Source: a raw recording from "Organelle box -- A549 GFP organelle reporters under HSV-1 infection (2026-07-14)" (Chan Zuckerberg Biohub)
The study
Live A549 human lung adenocarcinoma cells, each well carrying one GFP-tagged organelle marker, are left uninfected or infected with mCherry-tagged herpes simplex virus 1 at MOI 3 and imaged every 3 h on a spinning-disk confocal.

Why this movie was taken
It is one uninfected control field, from well B5, of 18 control and 32 infected fields filmed with this marker; nobody chose it for what it shows. Top left: GFP-tagged PNPLA2, listed as a lipid droplet marker (maximum projection, which may not span the whole cell depth). Top right: label-free phase reconstructed from brightfield, one plane. Bottom left: the virus's mCherry channel, which fills infected cells, one plane; no virus was added here. Bottom right: Hoechst (DNA), one plane. Seven frames, at 0, 3, 6, 9, 12, 15 and 18 h after virus was added to the infected wells; 0.351 µm per pixel. Fluorescence has gamma 0.7 and fixed contrast; the brightest parts can saturate. Bleaching, drift and focus are uncorrected. Cells can move, divide or detach unseen between frames, and fields of one well may overlap.

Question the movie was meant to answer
Without virus, what do the PNPLA2 signal, the cells and their nuclei look like over 18 h, as a baseline for the infected wells?

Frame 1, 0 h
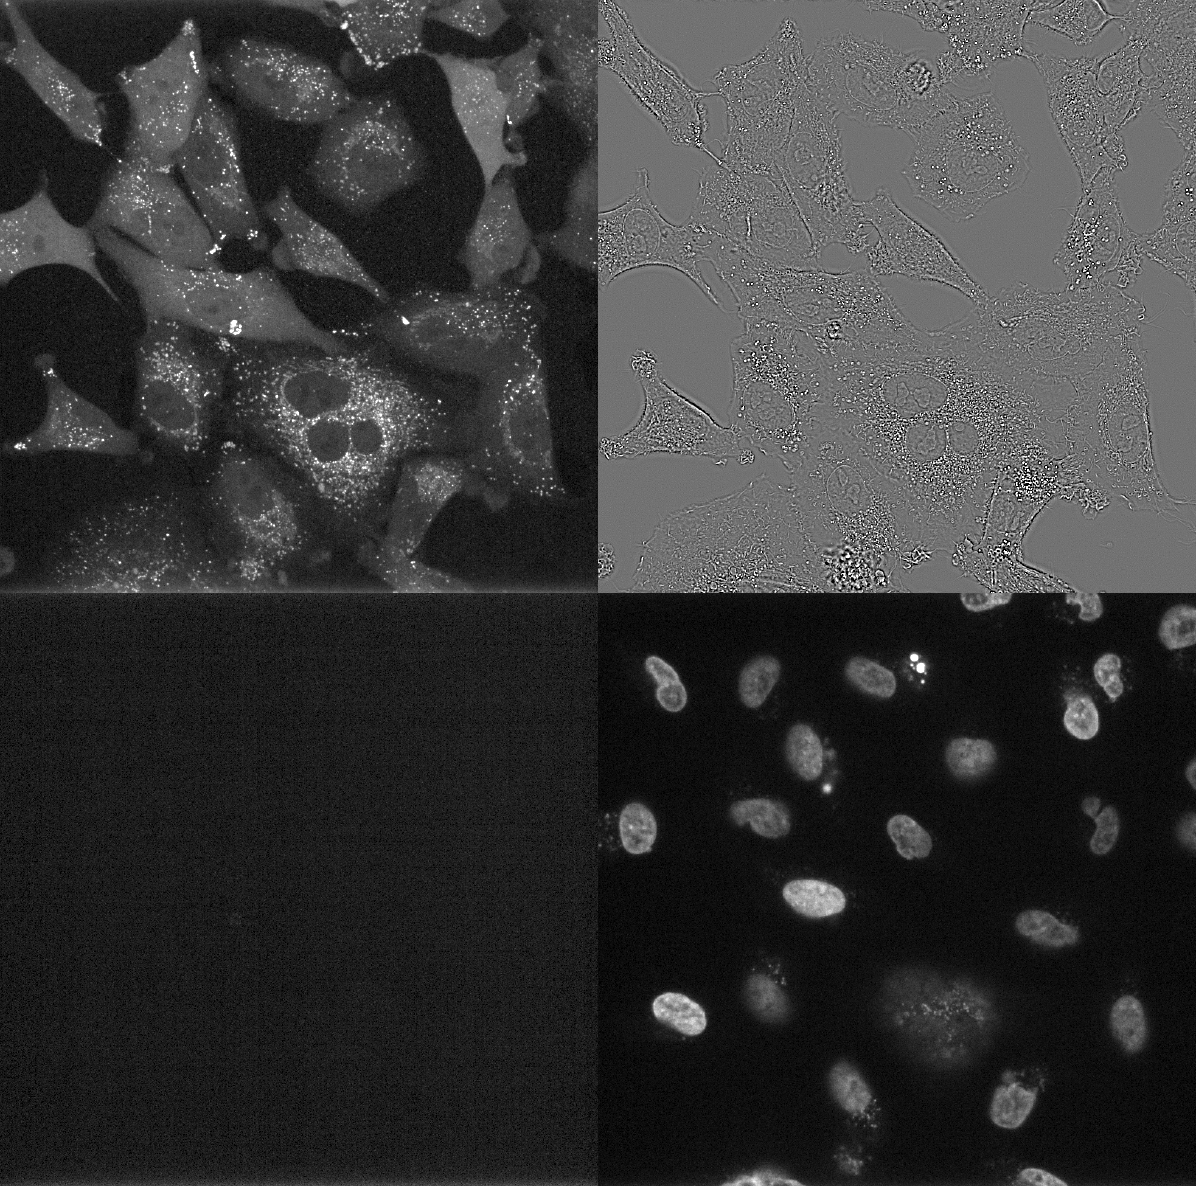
These A549 cells, a lung adenocarcinoma line with features of alveolar type II cells, store surplus fatty acids as triglyceride in lipid droplets. PNPLA2 (ATGL) docks on droplets and cuts the first fatty acid from each triglyceride, feeding mitochondrial oxidation, membrane synthesis and signalling. The marker therefore reports where the lipase sits, not how fast it works. HSV-1 remodels host membranes and metabolism, and this uninfected well shows how much the lipase pattern changes without it.

At 0 h the population is subconfluent, spread and attached, with no cell-filling mCherry; only a trace lies at a cluster of very bright PNPLA2 globules, probably autofluorescence. PNPLA2 is split between a diffuse pool and puncta, probably droplet-bound lipase, and the balance differs between neighbours: some cells are almost uniformly filled, others densely speckled. The largest cell in full view holds three nuclei that exclude most of the marker, ringed by crowded puncta and matching granules in phase. It probably arose by failed cytokinesis or fusion; its Hoechst signal is blurred, likely because its nuclei lie outside the imaged plane. Most other nuclei are smooth ovals, though several are lobed or notched, so irregular nuclei belong to the baseline. Compact, intensely Hoechst-stained bodies lie in rounded granular masses beside two nuclei, probably apoptotic remains. Fainter perinuclear Hoechst specks may be dye trapped in lysosomes.

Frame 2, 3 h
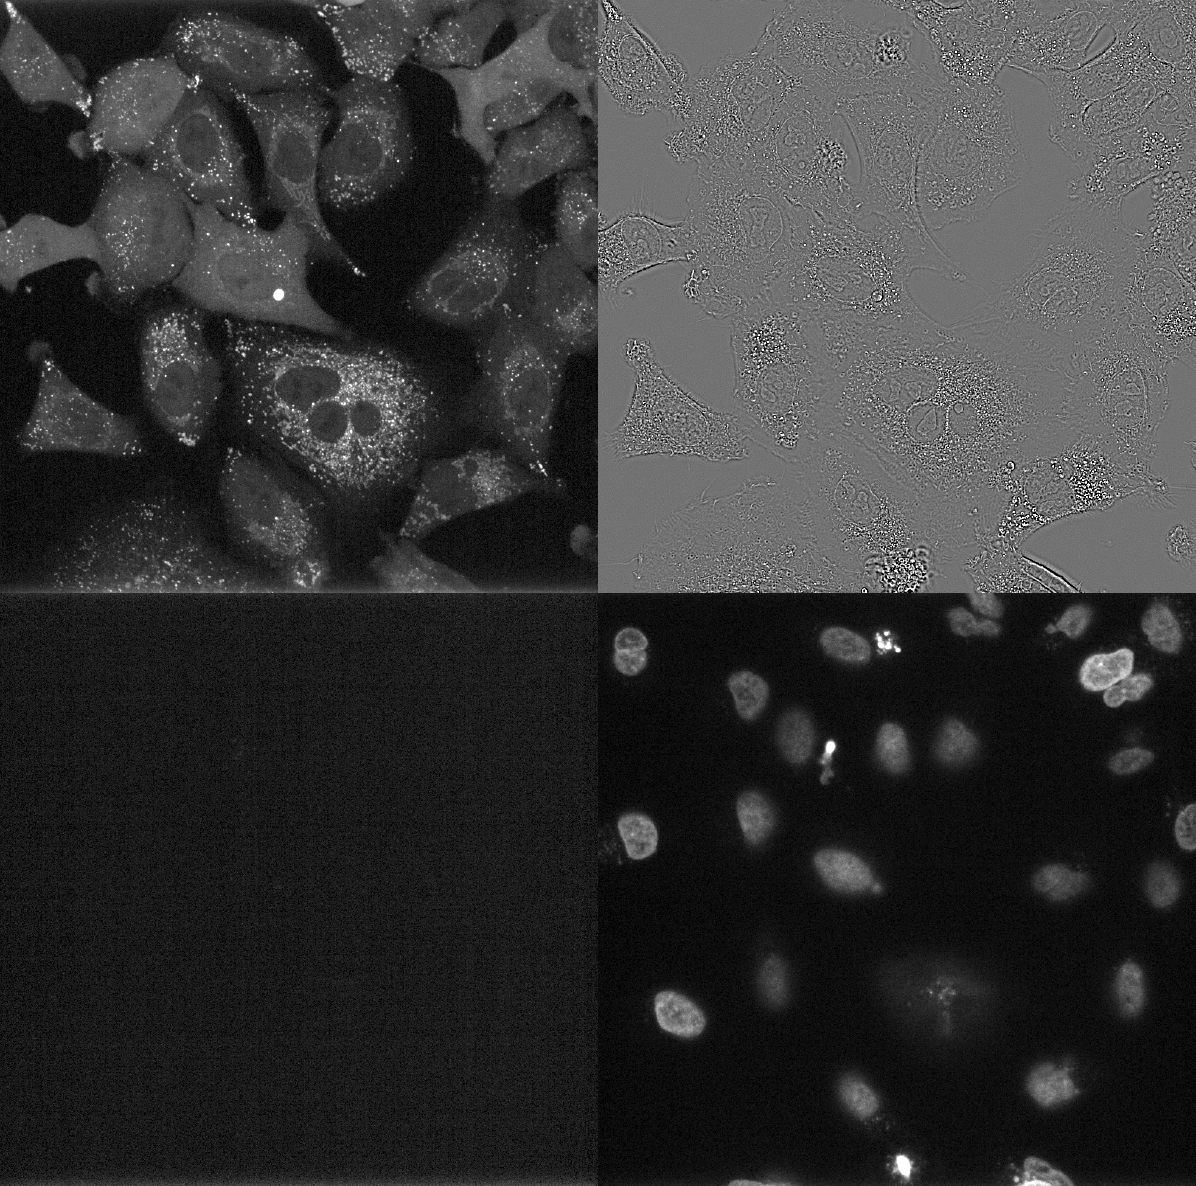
The uninfected cells are mostly crawling and rearranging, while neighbours keep their different PNPLA2 balances. One slender cell has probably moved its nucleus about 32 µm into the gap between its neighbours, trailing a long tail as it pulls its rear free. Fine PNPLA2 filaments run beside its nucleus into the tail, perhaps lipase on ER or mitochondria rather than on droplets. In the elongated cell beside the trinucleate giant, the puncta and matching phase granules already gathered on one side of the nucleus extend 2–3 µm farther toward that end, so lipase-bearing organelles can shift without infection. The giant's puncta stay dense, and its Hoechst specks now gather between the nuclei, consistent with lysosomes drawn toward a microtubule-organising centre, though a focus shift could contribute.

The apoptotic fragments near the top travel with the adjacent nucleus, suggesting that its cell has engulfed or is carrying them. A second granular mass keeps its bright Hoechst body, and a third, below the giant, now shows an intense one, probably more dead or dying cells. The brightest PNPLA2 globule coincides with a Hoechst speck and a trace of mCherry-channel signal, as does the second mass, so both may be autofluorescent debris. No mitosis is visible.

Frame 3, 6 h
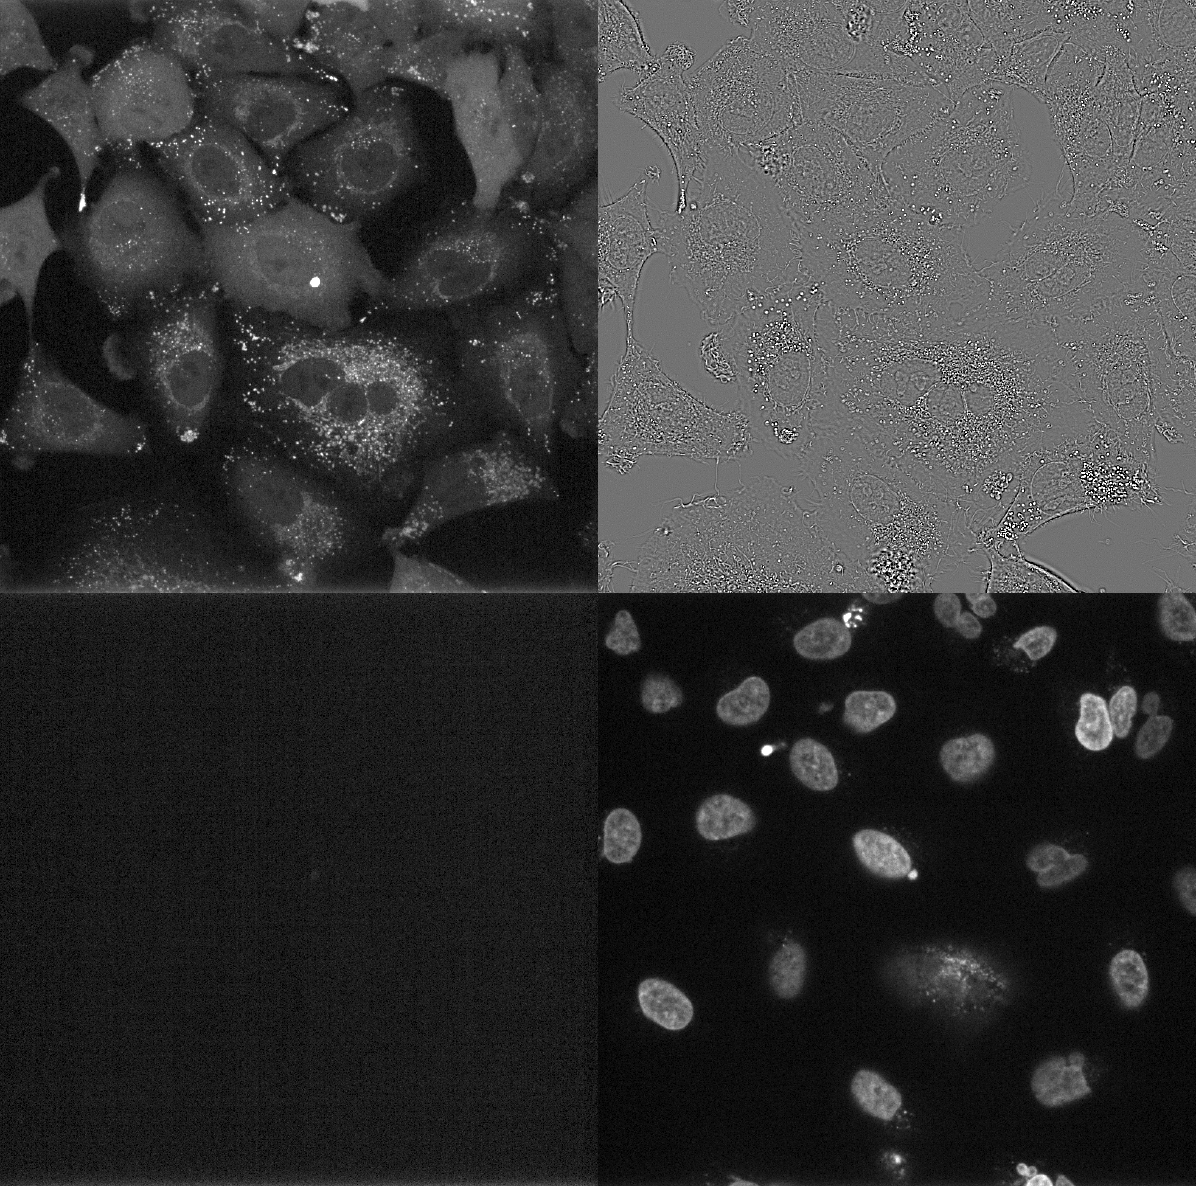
The uninfected cells keep crawling and respreading. The slender cell has drawn in its long tail and broadened between its neighbours, its nucleus moving a further 16 µm or so in the same direction, so the earlier elongation was one stroke of forward migration: front advance, then rear release. In the elongated cell beside the giant, the puncta and phase granules have drawn back 1–2 µm toward the nucleus but stay mostly on the same side, so lipase-bearing organelles shift back and forth, probably along microtubules. The giant's puncta still surround its nuclei with only slight bias. Several cells show clearer PNPLA2 rims around the nucleus, perhaps an ER or nuclear-envelope pool. Sharper chromatin suggests a focus shift, which could also explain the giant's extra Hoechst specks.

The apoptotic fragments near the top still accompany the same nucleus, strengthening the case for carriage by that cell. The bright globule moved about 14 µm with its nucleus and Hoechst speck, so it is internalised or attached. No mitosis or cell-filling mCherry is visible.

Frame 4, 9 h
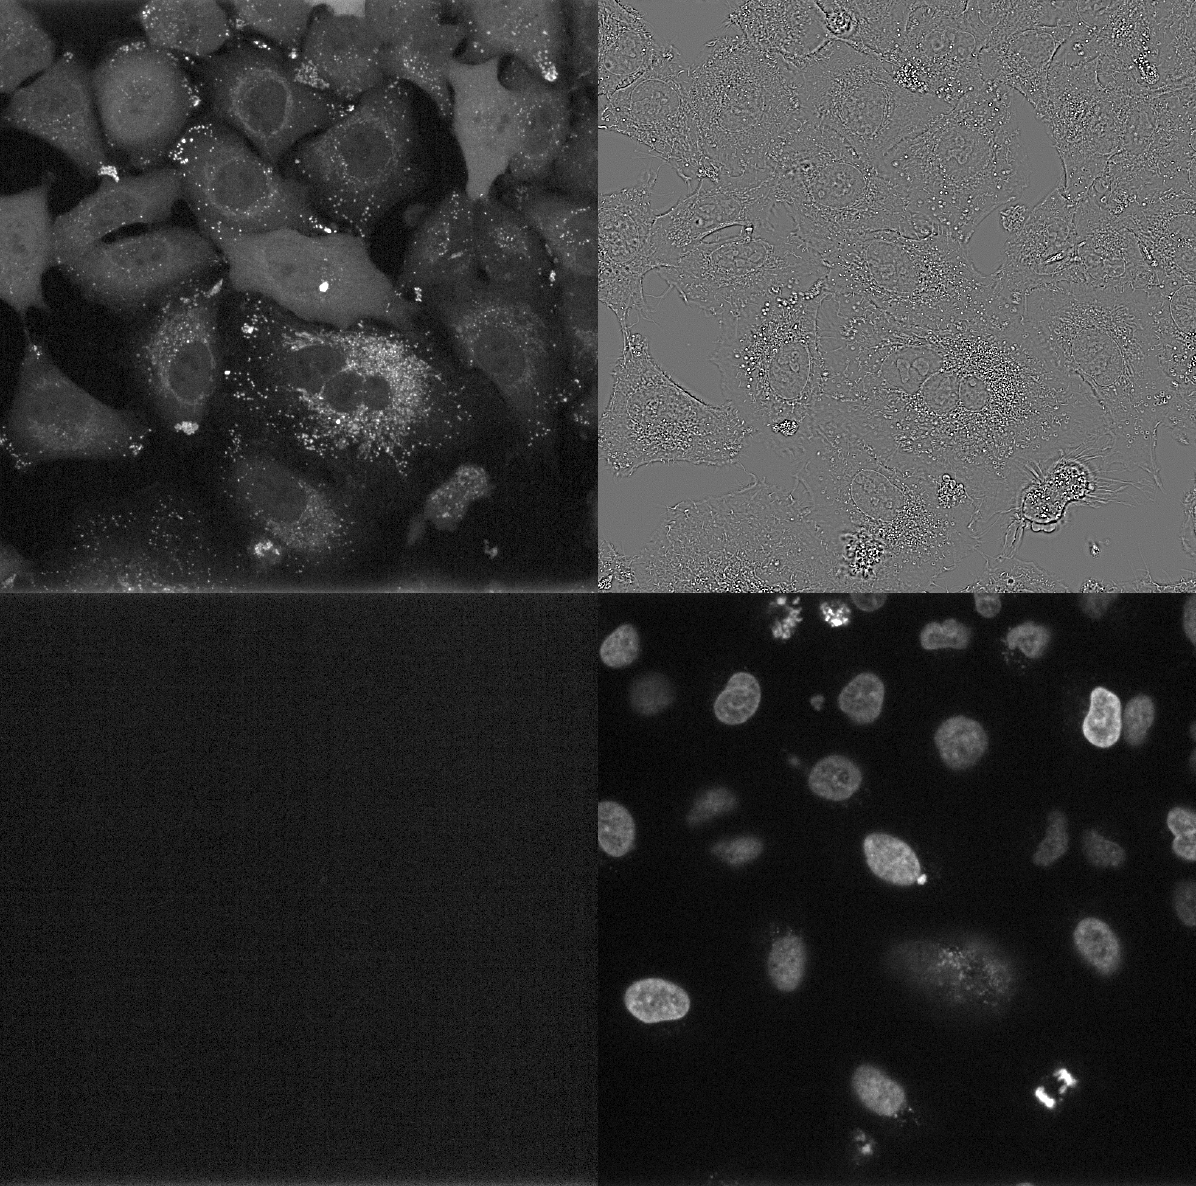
The uninfected population is now visibly cycling. The cell with the lobed nucleus and polar granule cluster below the giant has rounded, leaving retraction fibres anchored. Its condensed chromatin forms two masses about 10 µm apart, across a waisted, blebbing cell body, which fits late anaphase or telophase; a small piece trailing one mass may be a lagging chromosome. PNPLA2 puncta and phase granules fill both lobes, with similar total punctate signal in each, so the cluster that crowded one pole before mitosis has been dispersed and both daughters receive lipase-bearing organelles.

Two other cells have probably divided and respread since 6 h: the single nucleus left of the globule-bearing cell, and the notched one to its right, have each given way to a pair of smaller, dimmer nuclei in adjacent cells. Near the top, the nucleus accompanied by apoptotic fragments has given way to clumped chromatin inside an intact PNPLA2-filled cell, probably prometaphase, though early death remains possible; the fragments remain beside it.

The giant's puncta thin out on one side of its nuclei, and it has not divided. No cell-filling mCherry appears.

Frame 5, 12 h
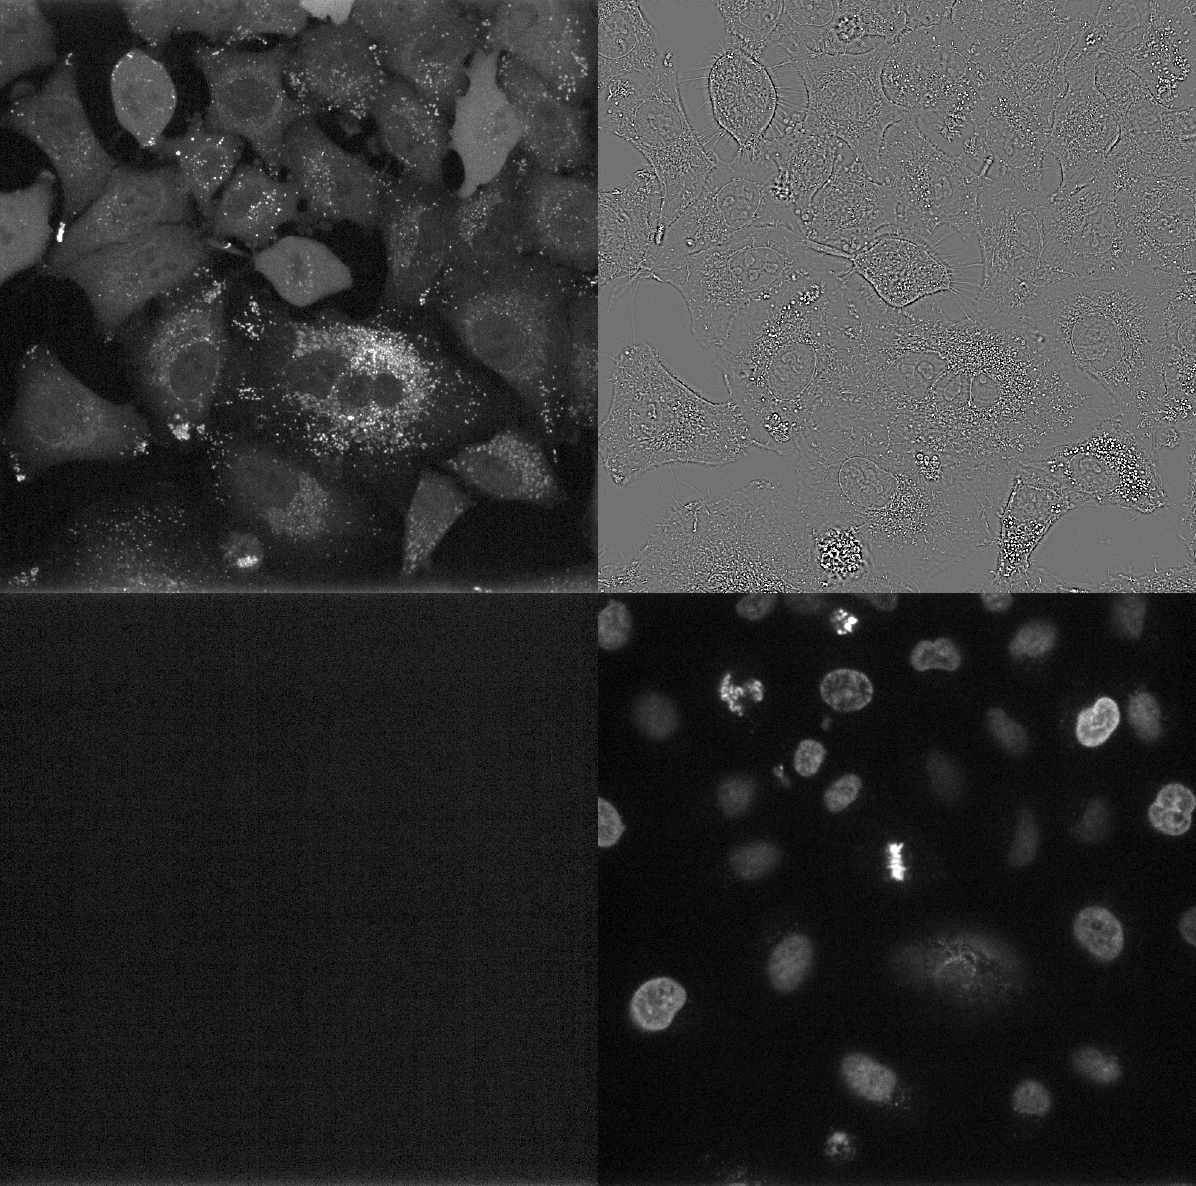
Cell division now dominates this uninfected field. The late-mitotic cell below the giant has completed separation into two respread daughters; both keep crowded phase granules and PNPLA2 puncta, but the larger daughter carries nearly twice the punctate lipase signal. Its greater size explains part of this, and since the two lobes looked similar before separation, unequal inheritance is not established. Two more cells above the globule-bearing cell have each given way to a pair of smaller nuclei in adjacent cells, probably divisions completed between frames.

The globule-bearing cell has itself contracted, with retraction fibres anchoring it. Its chromosomes form a metaphase plate across the cell's long axis, so the spindle probably lies along that axis. Its globule and Hoechst speck are no longer visible there, either shed or carried outside the imaged depth by rounding. Near the upper left, another rounded cell has clumped, incompletely aligned chromosomes, probably prometaphase. A large, still-flat nucleus beside it has coarsely mottled chromatin within a smooth outline, perhaps prophase.

At the top, the clumped chromatin has been replaced by what look like two interphase nuclei, favouring mitosis over death; the apoptotic fragments persist. The giant remains undivided, its puncta still favouring one side. No cell-filling mCherry appears.

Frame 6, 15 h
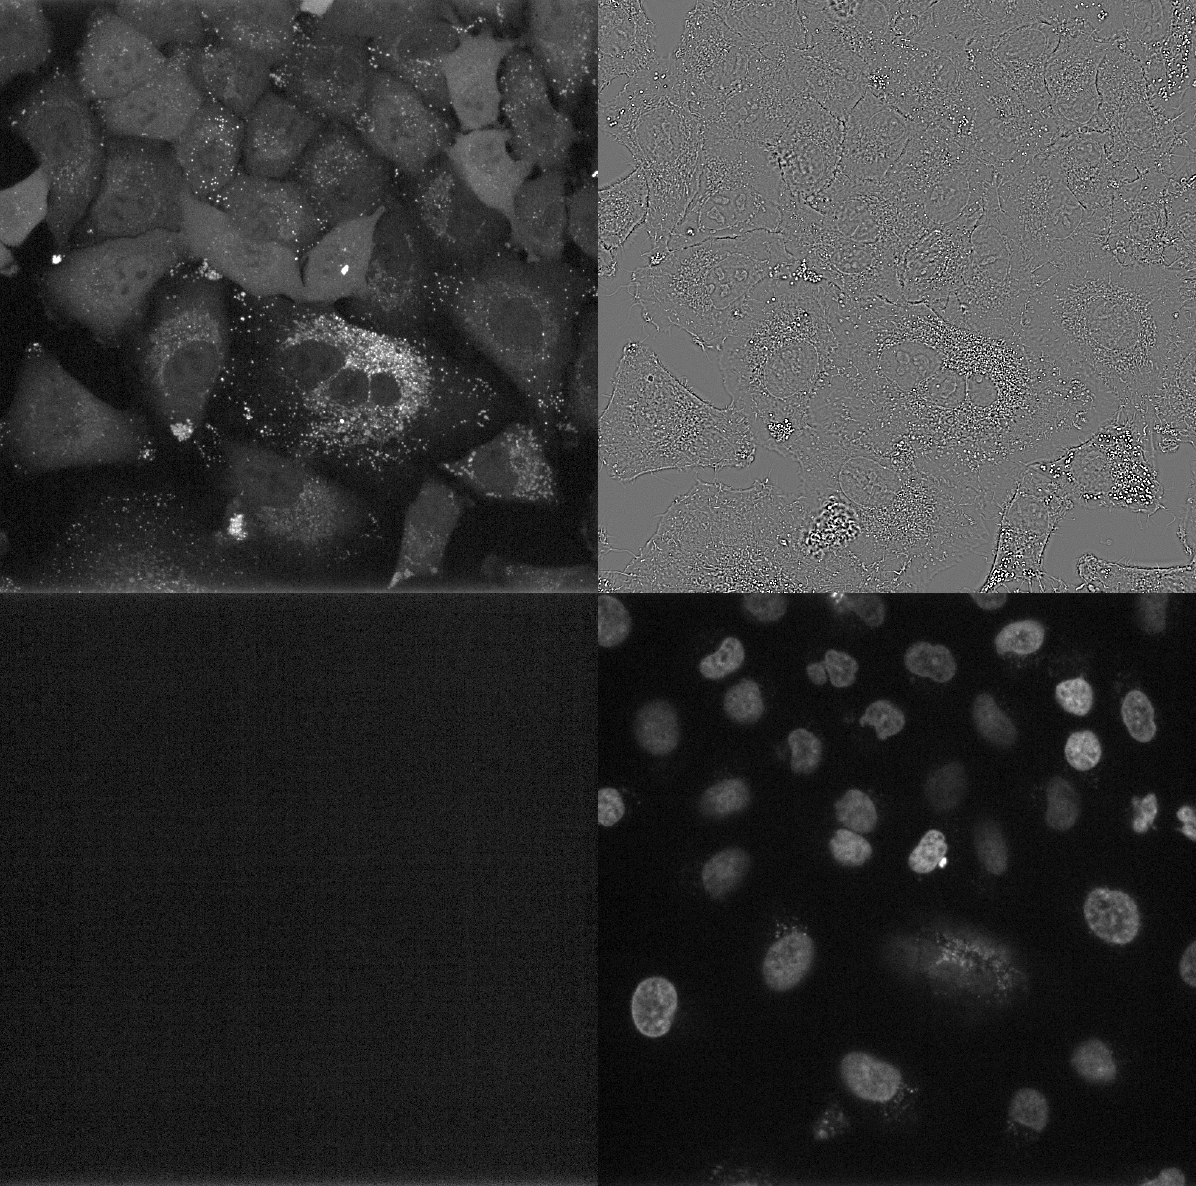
The uninfected population keeps proliferating, and the cells caught in mitosis at 12 h have now divided and flattened. The metaphase cell has probably yielded two daughters separated along the predicted spindle axis. One carries a bright PNPLA2 globule beside a Hoechst speck, so the globule probably lay outside the imaged depth during metaphase and passed to one daughter. The upper-left prometaphase cell has become two neighbours with mainly diffuse PNPLA2.

Three further nuclei have each given way to a pair, implying divisions completed between frames. One pair, at the right edge, is compact and crumpled, probably just past mitosis. Another, from the large mottled nucleus, includes a notched nucleus and one with a small satellite, perhaps a micronucleus from chromosome missegregation; irregular nuclei can thus arise without virus.

Below the giant, the puncta-rich daughter now carries about three times its sister's punctate PNPLA2, although the sister keeps dense phase granules. The pair has therefore diverged after separating, perhaps because lipase left the sister's droplets or because many phase granules are not droplets. The undivided giant's puncta favour one side more strongly. No cell-filling mCherry appears.

